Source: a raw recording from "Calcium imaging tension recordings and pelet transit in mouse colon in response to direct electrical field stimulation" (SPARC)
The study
Whole colons were excised from adult mice, flushed of contents and perfused with oxygenated Krebs-Ringers at 35 degrees. The aim was to determine how direct electrical stimulation of the colon affects colonic motility, using calcium imaging, three-channel tension recording and pellet transit.

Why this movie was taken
It is one of many calcium recordings from the middle colon, made in nitrergic neurons, cholinergic neurons or interstitial cells of Cajal. Here GCaMP6f is in nitrergic (nNOS) myenteric neurons; grey is GCaMP, brighter when calcium rises. The proximal colon, not the imaged region, is stimulated at 20 Hz for 10 s; the onset is not given. It is a single widefield view, apparently 10x from the file name; scale uncertain. There are 479 frames, each the mean of 5, covering about 143 s (about 0.3 s per frame) if 0.06 in the file name means seconds per raw frame. Averaging can blur fast events. Movement and bleaching are not corrected, so tissue shifts or focus changes can alter brightness. One contrast (gamma 0.8) is used throughout. The recording was not chosen for its content and may be uneventful.

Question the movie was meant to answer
Does calcium in nitrergic myenteric neurons of the middle colon, or the position of the tissue, change during the recording with proximal stimulation, and if so when and where?

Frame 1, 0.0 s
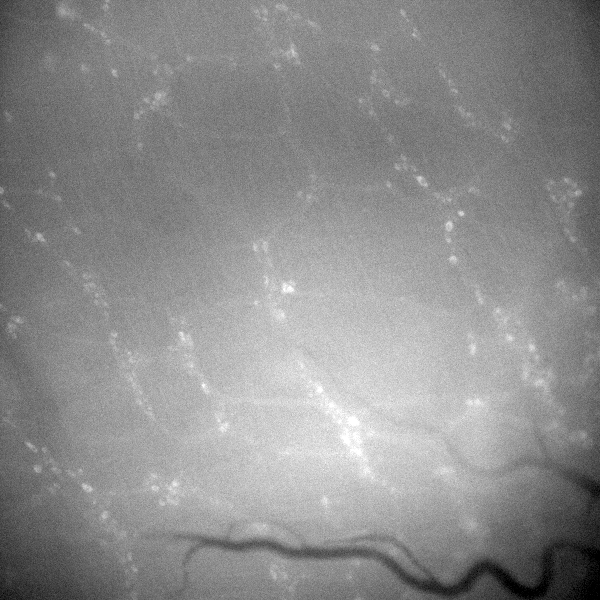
The nitrergic neurons of the middle colon lie in the myenteric plexus, the nerve network between the circular and longitudinal muscle layers. Here their GCaMP-expressing cell bodies appear as small bright spots clustered into ganglia, which form roughly parallel, oblique chains joined by faint fibre tracts. A dark, branching vessel crosses the wall beside the ganglia, probably because blood absorbs the light.

In mouse colon, most nNOS neurons are known to be inhibitory motor neurons or descending interneurons. Calcium entry during firing triggers release of nitric oxide, which relaxes smooth muscle directly and through interstitial cells. Their ongoing activity restrains contraction, and during propulsion they work alongside cholinergic neurons that excite the muscle. Stimulating the proximal colon tests whether activity travels down the gut to recruit these cells, and whether the wall then moves, since contraction or relaxation would displace ganglia and vessel together.

At this moment many neurons are visible at once, but one frame cannot separate firing from resting GCaMP fluorescence. The brightest ganglion, just above the vessel, also sits in the brightest background, so it may owe much of its signal to illumination, focus or dense labelling. Ganglia toward the vessel's thicker end look softer, probably because the wall curves out of focus. This frame is therefore the reference for calcium and position, not necessarily a quiet, pre-stimulus baseline.

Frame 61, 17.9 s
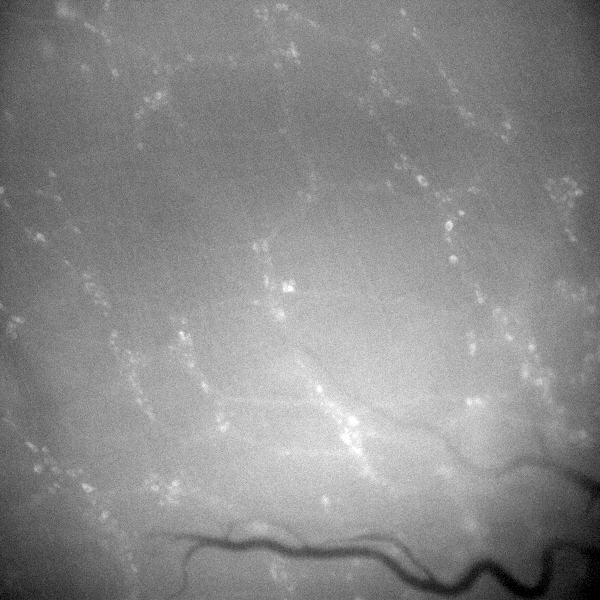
The nitrergic network stays essentially quiet over these 18 s: no ganglion shows a clear calcium rise, and no wave of brightening passes along the chains. The ganglia and vessel keep their positions, so the muscle makes no visible contraction or relaxation that shifts the wall in this view. The brightest ganglion dims slightly along with the tissue around it, which fits bleaching better than a fall in neuronal calcium.

In the chain on the vessel's thicker side, one large cell body now looks like a ring around a darker centre. GCaMP is usually kept out of the nucleus, so this is probably cytoplasm around an unlabelled nucleus, made clearer by a small focus shift, although a modest calcium change in that cell cannot be excluded.

The stimulus may not yet have begun, or its effect may not have reached the middle colon. Low-rate or brief firing could also be missed, so quiet here does not mean silent.

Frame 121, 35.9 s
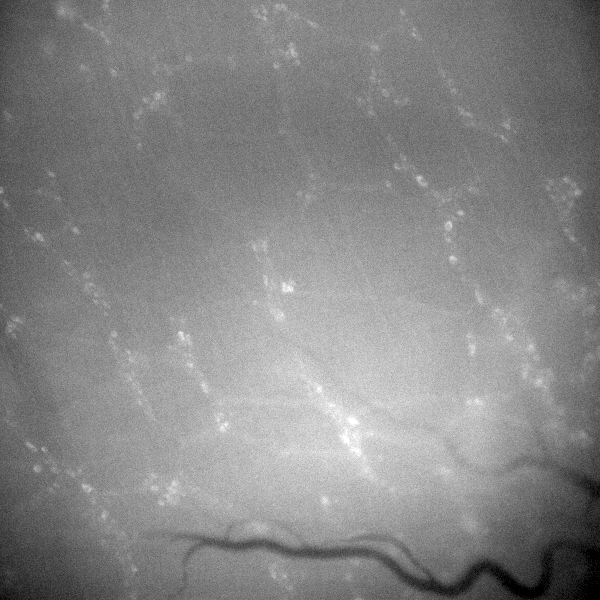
The nitrergic neurons still show no clear calcium rise: no ganglion brightens and stays bright, and no activation passes along the chains. If descending activity from the proximal colon were strongly recruiting these cells, many would be expected to brighten together, so either the stimulus has not begun or its effect here is too weak or brief to register.

The wall may have made one slight movement. Around 21 s ganglia and vessel shift together by about half a cell body, and they are almost back three seconds later. This could be a small muscle twitch transmitted through the tissue, but perfusion or passive drift would look similar, and no calcium change accompanies it. By 35.9 s the network is close to its earlier position.

The ring-shaped neuron now looks more filled and softer, and several other cell bodies have also lost definition. This favours a small focus change over firing in that cell.

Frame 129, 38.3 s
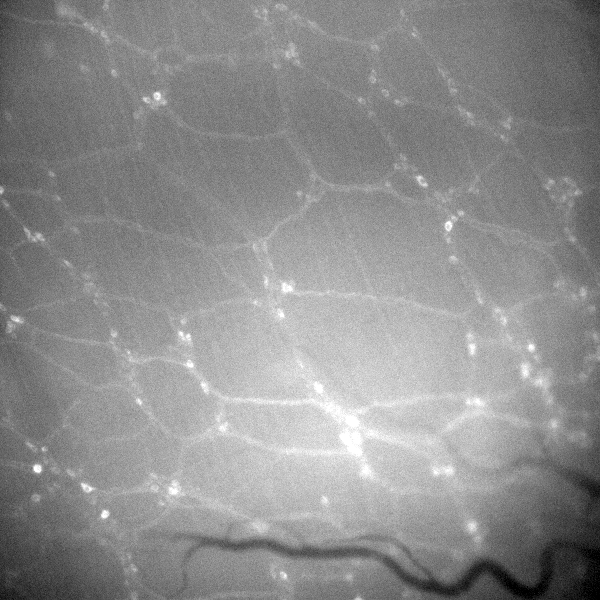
The nitrergic network switches on within about two seconds. Calcium starts to rise near 36.5 s in the fibre tracts and in the first cell bodies at almost the same moment. The tracts then climb slightly ahead, reaching half their rise near 37.5 s, about 0.3 s before the responding cell bodies on average, and some neurons follow only later. The whole visible plexus joins in, with no resolvable travelling front. The vessel and ganglia stay put and some neurons barely change beside bright neighbours, so neither movement nor focus explains this. The ring-shaped neuron is now much brighter around its dark nucleus, fitting a real cytoplasmic rise.

The gradual climb suggests repeated firing, with calcium accumulating faster than it is cleared. Proximal stimulation probably began just before this rise, driving long axons that carry spikes into the middle colon and recruit local neurons synaptically or by antidromic firing. In a published study with the same stimulus, nearly all nitrergic neurons of the middle colon responded in this way (PMC11937701). The small lead of the fibres may only mean that thin axons load with calcium faster than cell bodies.

The wall has not visibly moved. Nitric oxide release could hold the muscle relaxed, but this movie does not measure it.

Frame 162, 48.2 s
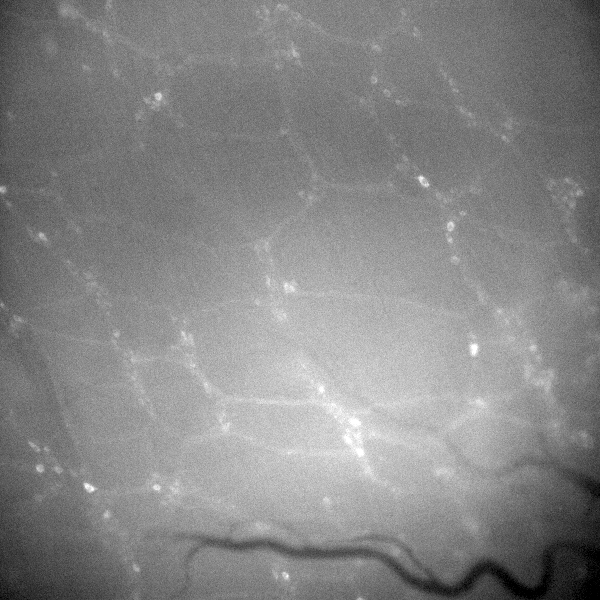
The nitrergic network peaks near 40 s, then calcium falls across the whole plexus, quickly until about 45 s and more slowly after. The fibre tracts and the responding cell bodies fall roughly in parallel, each keeping about a fifth to a quarter of its rise by 48.2 s, so many linking tracts are still faintly visible. The fine parallel fibres between ganglia, probably axons supplying the muscle, also fade. Most cell bodies dim, including the ring-shaped neuron, but a few stay bright, notably one in the chain on the vessel's thicker side. Those cells may still be firing strongly, or may clear or buffer calcium more slowly.

If a 10 s train began near 36.4 s, it would end near 46.5 s on the labelled clock. It would end near 48.5 s if raw frames were 0.05 s apart, as in a published protocol with the same stimulus (PMC11937701). Either way the fall begins well within the train, so spike failure along axons, synaptic depression or weakening calcium entry is more likely than the stimulus stopping, and the remaining signal may be calcium still driven by it.

The ganglia shift sideways by only about a quarter of a cell body, with no clear contraction. The dark band along the plexus edge opposite the thicker vessel end, probably a vessel or fold, sharpens a little, suggesting small movement or refocusing between layers; softer focus may exaggerate some dimming.

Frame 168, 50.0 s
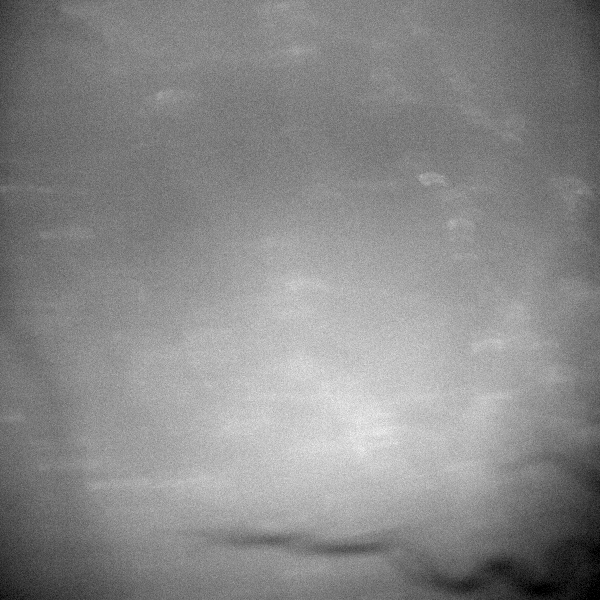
The colon wall suddenly moves. Until 49.7 s the ganglia and vessel hold still while nitrergic calcium takes a last step down: the fibre tracts drop from about a quarter of their rise at 48.4 s to about a tenth by 49.3 s, and the cell bodies dim with them. This second, quicker fall probably marks the end of the stimulus train. By 50.0 s every cell body is smeared sideways toward the vessel's thicker end. Neurons on the opposite side travel about twice as far as those near that end, so the tissue is probably shortening along this direction, not just shifting as a rigid sheet. That suggests muscle contraction, here or in neighbouring colon pulling on this region, though an outside disturbance remains possible.

The movement thus begins only one to two seconds after the apparent end of stimulation, as fibre calcium nears its resting level. In other gut preparations muscle often contracts in rebound once inhibitory input stops, with cholinergic neurons contributing. In a published mouse colon study, proximal stimulation likewise produced middle-colon contractions during the train or, most often, just after it (PMC11937701). The timing fits release from inhibition, but one movement cannot prove it.

The neurons' apparent dimming at 50.0 s says nothing about calcium, because motion spreads their light.

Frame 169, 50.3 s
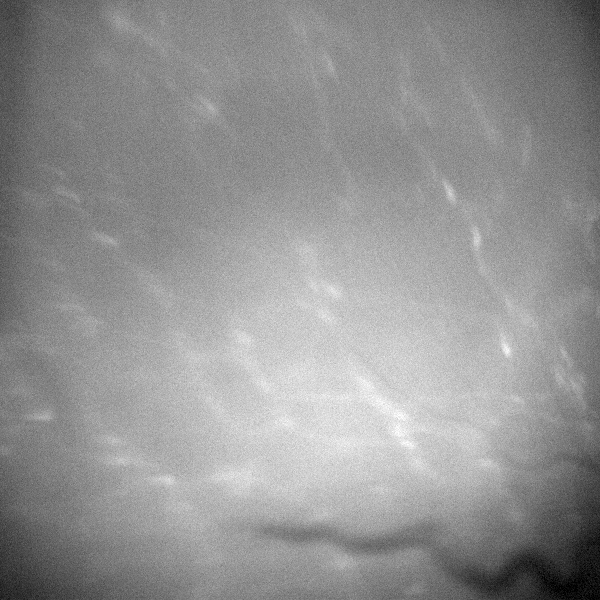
The colon wall keeps moving toward the vessel's thicker end but is turning: the sideways smears of 50.0 s have become shorter oblique streaks farther along that path, so the tissue is still in motion within this frame, now partly along the chains. The gradient persists, with neurons on the opposite side travelling roughly twice as far as those nearest the thicker end. Neurons farthest from the vessel also move toward it, while those near it shift slightly the other way, so the tissue draws together in both directions. This supports muscle contraction over simple sliding of the preparation, probably with circular and longitudinal muscle both involved, although pulling by adjacent colon or tilting of the wall could add to it.

The ganglia and fibre tracts seem to brighten, but their light is less spread than at 50.0 s and the whole field, including areas without neurons, has brightened as the tissue moved. This is not evidence that nitrergic neurons are firing again.

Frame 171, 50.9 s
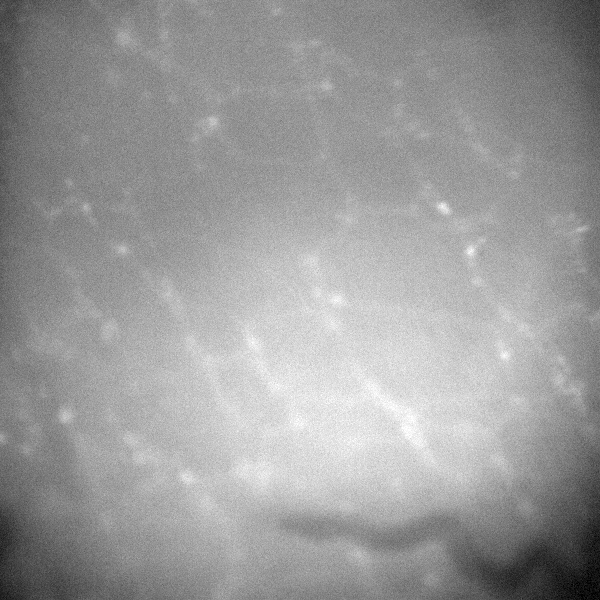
The colon wall is still contracting, but more slowly. Neurons on the side away from the vessel's thicker end keep travelling toward that end, mostly before 50.6 s. Those in the far chain on the thicker side stop, then drift slightly back the other way. Neurons farthest from the vessel move toward it while the vessel itself moves toward them. The tissue is thus converging on a zone between the brightest ganglion and the thicker-side chain, shortening by roughly 5 percent both along and across the view since 50.3 s. This favours active shortening of both muscle layers within this region over sliding or a one-sided pull, although tilting or bulging of the wall could add to it.

Cell bodies become round again at 50.6 s, showing that their streaks were motion blur, then soften by 50.9 s as the wall probably leaves focus. Meanwhile the whole field glows about 15 percent brighter than before the movement, including regions between chains. Thicker or raised tissue would do this, and out-of-focus calcium signal could contribute. No nitrergic calcium rise can be separated from these changes in any ganglion, so the contraction proceeds without evident renewed nitrergic activation, consistent with release from inhibition but not proof of it.

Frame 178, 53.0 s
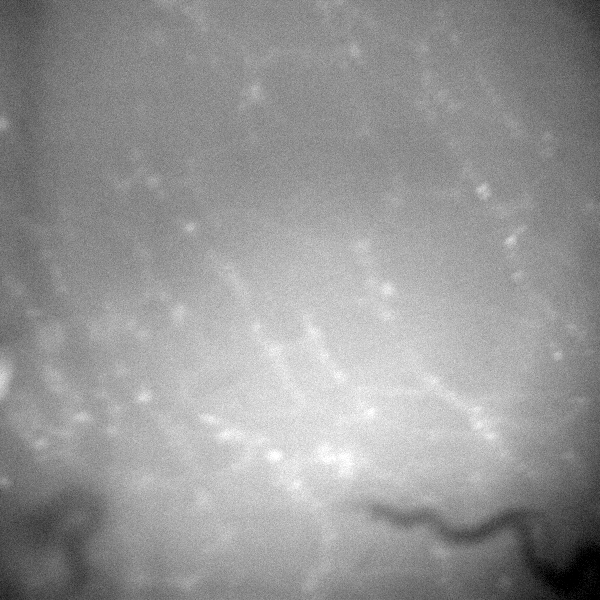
The colon wall pauses, then moves again in a second phase. Until 51.5 s most neurons barely shift, those on the vessel's thicker side drifting slightly back; by 52.1 s the whole plexus is travelling toward the thicker end, and it is still moving at 53.0 s. The drift carries in another dark vessel or fold at the trailing edge.

Neurons on the trailing side again travel farther, so neighbouring chains draw somewhat less than a tenth closer, while neurons along several chains spread apart by a similar amount. Ganglia in mouse colon usually lie along the circumference, so this probably means longitudinal shortening as circular muscle is stretched or relaxes. In a published study of mouse middle colon, neurogenic contractions often began with a movement tied to longitudinal muscle calcium before circular muscle joined in (PMC11937701). Simultaneous shortening of both layers, which I favoured at 50.9 s, no longer fits, although pulling by adjacent colon or tilting of the wall could contribute.

The brightest ganglion resolves into separate neurons and the vessel sharpens while the thicker-side chain softens, so the wall is tilting through focus. The apparent brightening near the vessel's thin end is therefore not clear evidence of renewed nitrergic firing.

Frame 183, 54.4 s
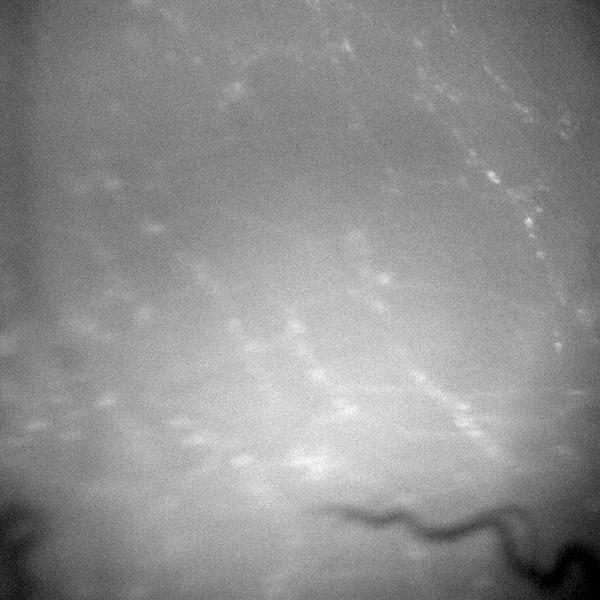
The colon wall reverses direction. The plexus keeps travelling toward the vessel's thicker end until about 53.6 s, slowing, then turns back and is still gathering speed at 54.4 s. The vessel and the neurons on the far side from the thicker end retreat about three to six cell bodies, most near the vessel, while the chain on the thicker side hardly moves. Neighbouring chains therefore separate by nearly a tenth, reversing the earlier crowding, whereas spacing along the chains changes only slightly.

The wall is thus re-lengthening across the chains. If the chains lie along the circumference, longitudinal muscle is probably relaxing after a brief contraction, with elastic recoil helping. Contracting colon beyond the view could also be stretching this region.

Cell bodies and fine fibres sharpen together until 53.6 s. The retreating neurons then streak and dim while the thicker-side chain stays crisp. Focus and motion explain these changes, so renewed nitrergic inhibition could drive the relaxation, but no calcium rise here demonstrates it.

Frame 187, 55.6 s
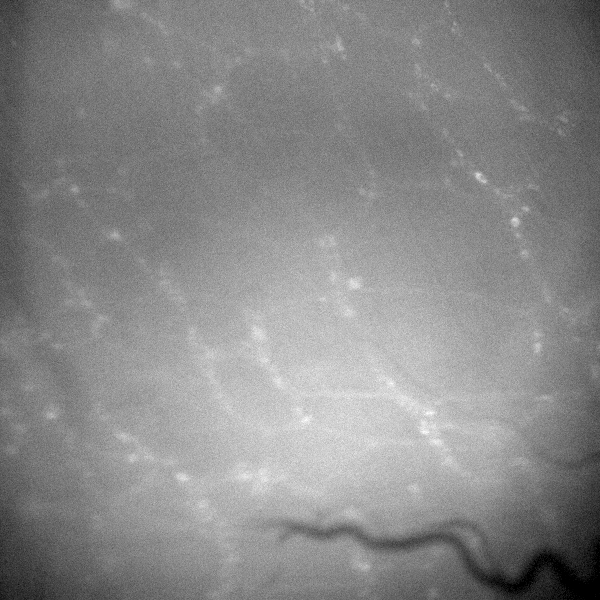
The colon wall keeps re-lengthening across its ganglion chains, but the retreat is slowing. The trailing neurons move away from the vessel's thicker end by a smaller step in each frame up to 55.6 s. The chain on the thicker side, almost fixed before, now follows by about two cell bodies, so the gap between chains widens by only another 6 percent or so. Spacing along the chains hardly changes.

The retreat is uneven: neurons near the vessel travel roughly four to seven cell bodies, but those farthest from it two or fewer. Longitudinal muscle relaxing with elastic recoil could explain the widening, but the shear suggests that neighbouring colon is also pulling or the wall is tilting.

Streaked neurons become compact, the vessel's fork sharpens and fibres linking the chains re-emerge as the wall slows and returns to focus. The brightest ganglion dims as it moves out of the bright background. Neither change shows altered nitrergic calcium.

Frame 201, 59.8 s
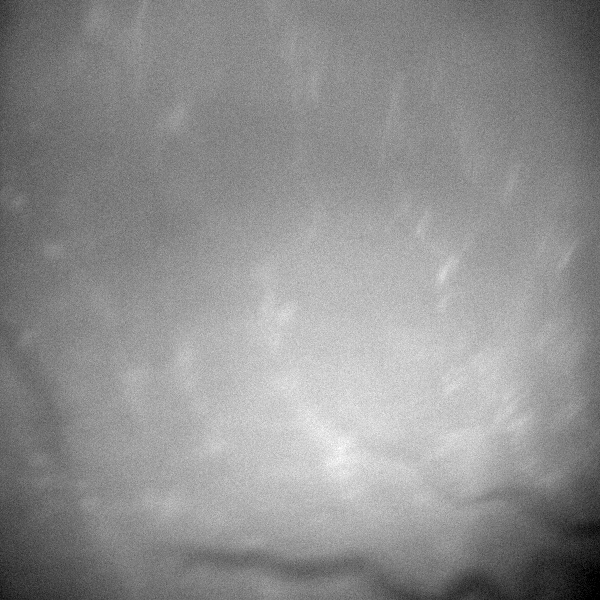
The colon wall stops re-lengthening, hesitates, then is pulled abruptly in a new direction. The neurons near the vessel finish their retreat by about 57.1 s and then barely move. Those farthest from the vessel swing back toward its thicker end until 58.3 s, so the wall is being sheared or rotated rather than resting.

Between 59.2 and 59.8 s the whole plexus jumps several cell bodies away from the thicker end and toward the vessel. This is too sudden for the slow relaxation and recoil I proposed earlier. The thicker-side chain travels toward the vessel more than the vessel moves, and its neurons draw together by somewhat less than a tenth. If chains lie along the circumference, circular muscle is probably contracting here, though a pull from neighbouring colon or tilting of the wall could do much of this. In published middle-colon recordings the local circular contraction likewise came second, in a direction opposite to the first movement (PMC11937701).

The brightest ganglion resolves into separate neurons at 57–58 s as focus improves, and the fibre tracts are then no brighter than weak resting GCaMP, so the plexus is not strongly active just before the jump. Neurons and vessel then blur together. Nitrergic calcium cannot be read through this, so the neurons' role in the jump remains open.

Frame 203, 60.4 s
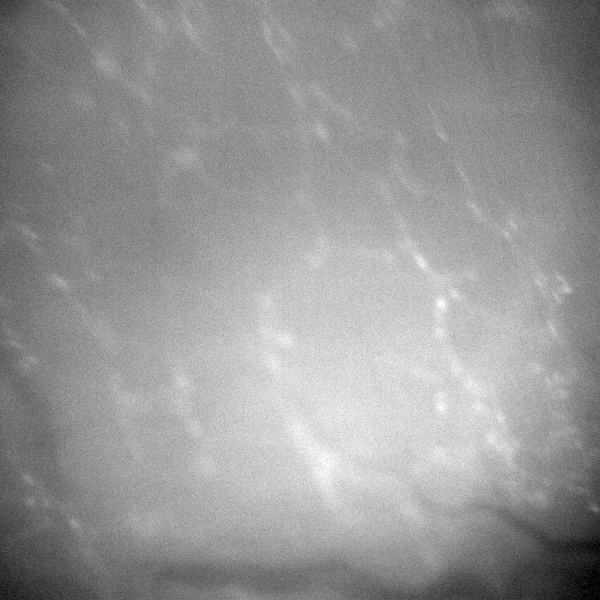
The colon wall keeps shortening toward the vessel, but the abrupt pull is fading. The neurons still travel toward the vessel, mostly half to three-quarters as far after 60.1 s as in the step before. The brightest ganglion, beside the vessel, moves least, while neurons farther from it come faster, so the distance along the central chains shrinks by a further 7 or 8 percent. If those chains lie along the circumference, this strengthens the case for circular muscle contracting here, although tilting of the wall could also shorten them in projection.

The pull away from the vessel's thicker end has ended. Neurons on the opposite side now drift slightly back toward that end, while the thicker-side chain moves almost straight toward the vessel. Elastic recoil or returning longitudinal tension could cause this turn.

Thicker-side neurons contract from streaks into compact bodies and their fibres reappear, as expected when tissue slows and refocuses. Renewed nitrergic calcium entry therefore cannot be inferred.

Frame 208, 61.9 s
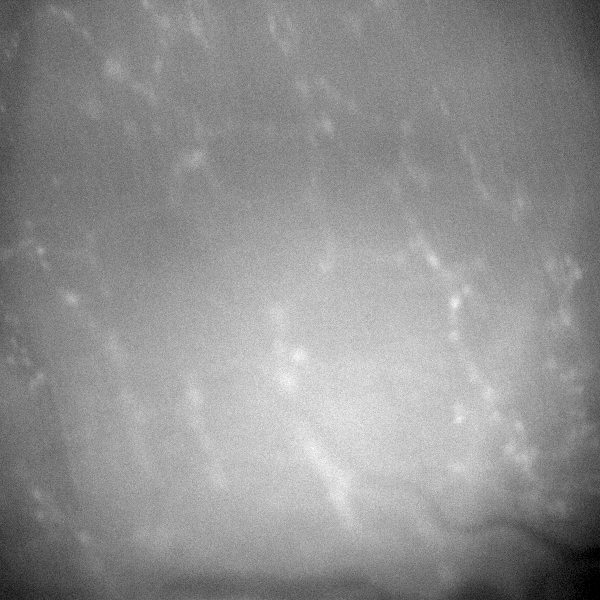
The colon wall turns from shortening to lengthening along its ganglion chains. Until about 61.0 s the neurons still creep toward the vessel. The ganglia farthest from it, with the thicker-side chain, then stop, reverse and gather speed away from it, while the brightest ganglion keeps moving the other way. The central chains stretch by nearly a tenth, undoing most of their last shortening, while spacing between chains hardly changes.

If chains lie along the circumference, circular muscle is probably relaxing after a contraction of about two seconds, with elastic recoil helping. Neighbouring colon pulling, or the wall untilting, would look similar. The whole plexus also slips about one cell body toward the vessel's thicker end.

Neurons and fibres sharpen together at 60.7–61.0 s, then many soften, as expected from focus. One neuron near the brightest ganglion stays bright and compact, but an isolated calcium rise cannot be separated from focus, so nitrergic drive of this relaxation remains unproven.

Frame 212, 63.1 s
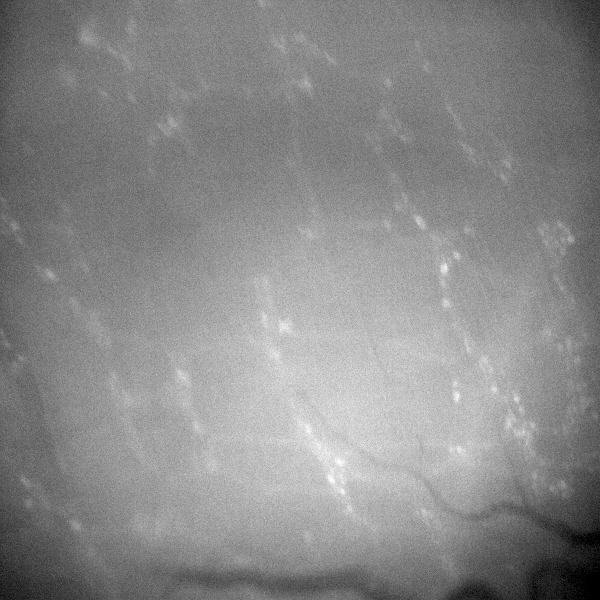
The colon wall keeps lengthening along its ganglion chains, which suggests relaxation and recoil are continuing, and the stretch now takes the vessel with it. The brightest ganglion, which had been moving the opposite way, turns and follows. The neurons farthest from the vessel travel four to five cell bodies away from it, while those beside it travel about two, so the central and thicker-side chains lengthen by a further 5 percent or so. If chains lie along the circumference, circular muscle is probably still relaxing, but because the whole plexus also translates, neighbouring colon is probably pulling or the wall recoiling as a sheet.

From 62.5 s the neurons also move away from the vessel's thicker end, those on the opposite side most, so the chains spread apart by a few percent. The earlier drift toward that end is thus undone.

Neurons, vessel branches and linking fibres all sharpen together, indicating refocusing. The neuron that stood out at 61.9 s no longer does so, which weakens an isolated calcium rise there. No separate nitrergic activation is evident.

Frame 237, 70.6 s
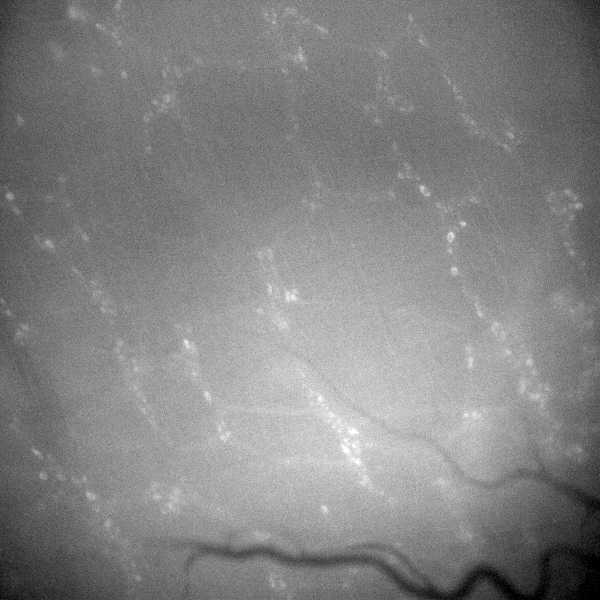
The colon wall coasts to a stop and the nitrergic network stays quiet. The plexus keeps moving away from the branching vessel until about 65.5 s, then barely creeps. The vessel and all the chains travel about three to four cell bodies together. The central chains keep almost the same length, so the lengthening that suggested circular muscle relaxation has stopped, and neighbouring colon pulling or passive recoil probably carries this region. Neurons near the vessel also drift toward its thicker end, while those farthest away slip slightly the other way, a mild shear.

Many cell bodies sharpen, and several in the thicker-side chain show dark nuclei inside bright cytoplasm, while a winding vessel comes into focus at the edge. The wall has thus settled near the focal plane, which explains the crisper neurons. With the tissue nearly still from 67 s, calcium is easier to judge: no ganglion or tract brightens progressively as at 36–40 s. The wall can therefore rest without renewed strong nitrergic activation, though low-rate firing could escape detection.

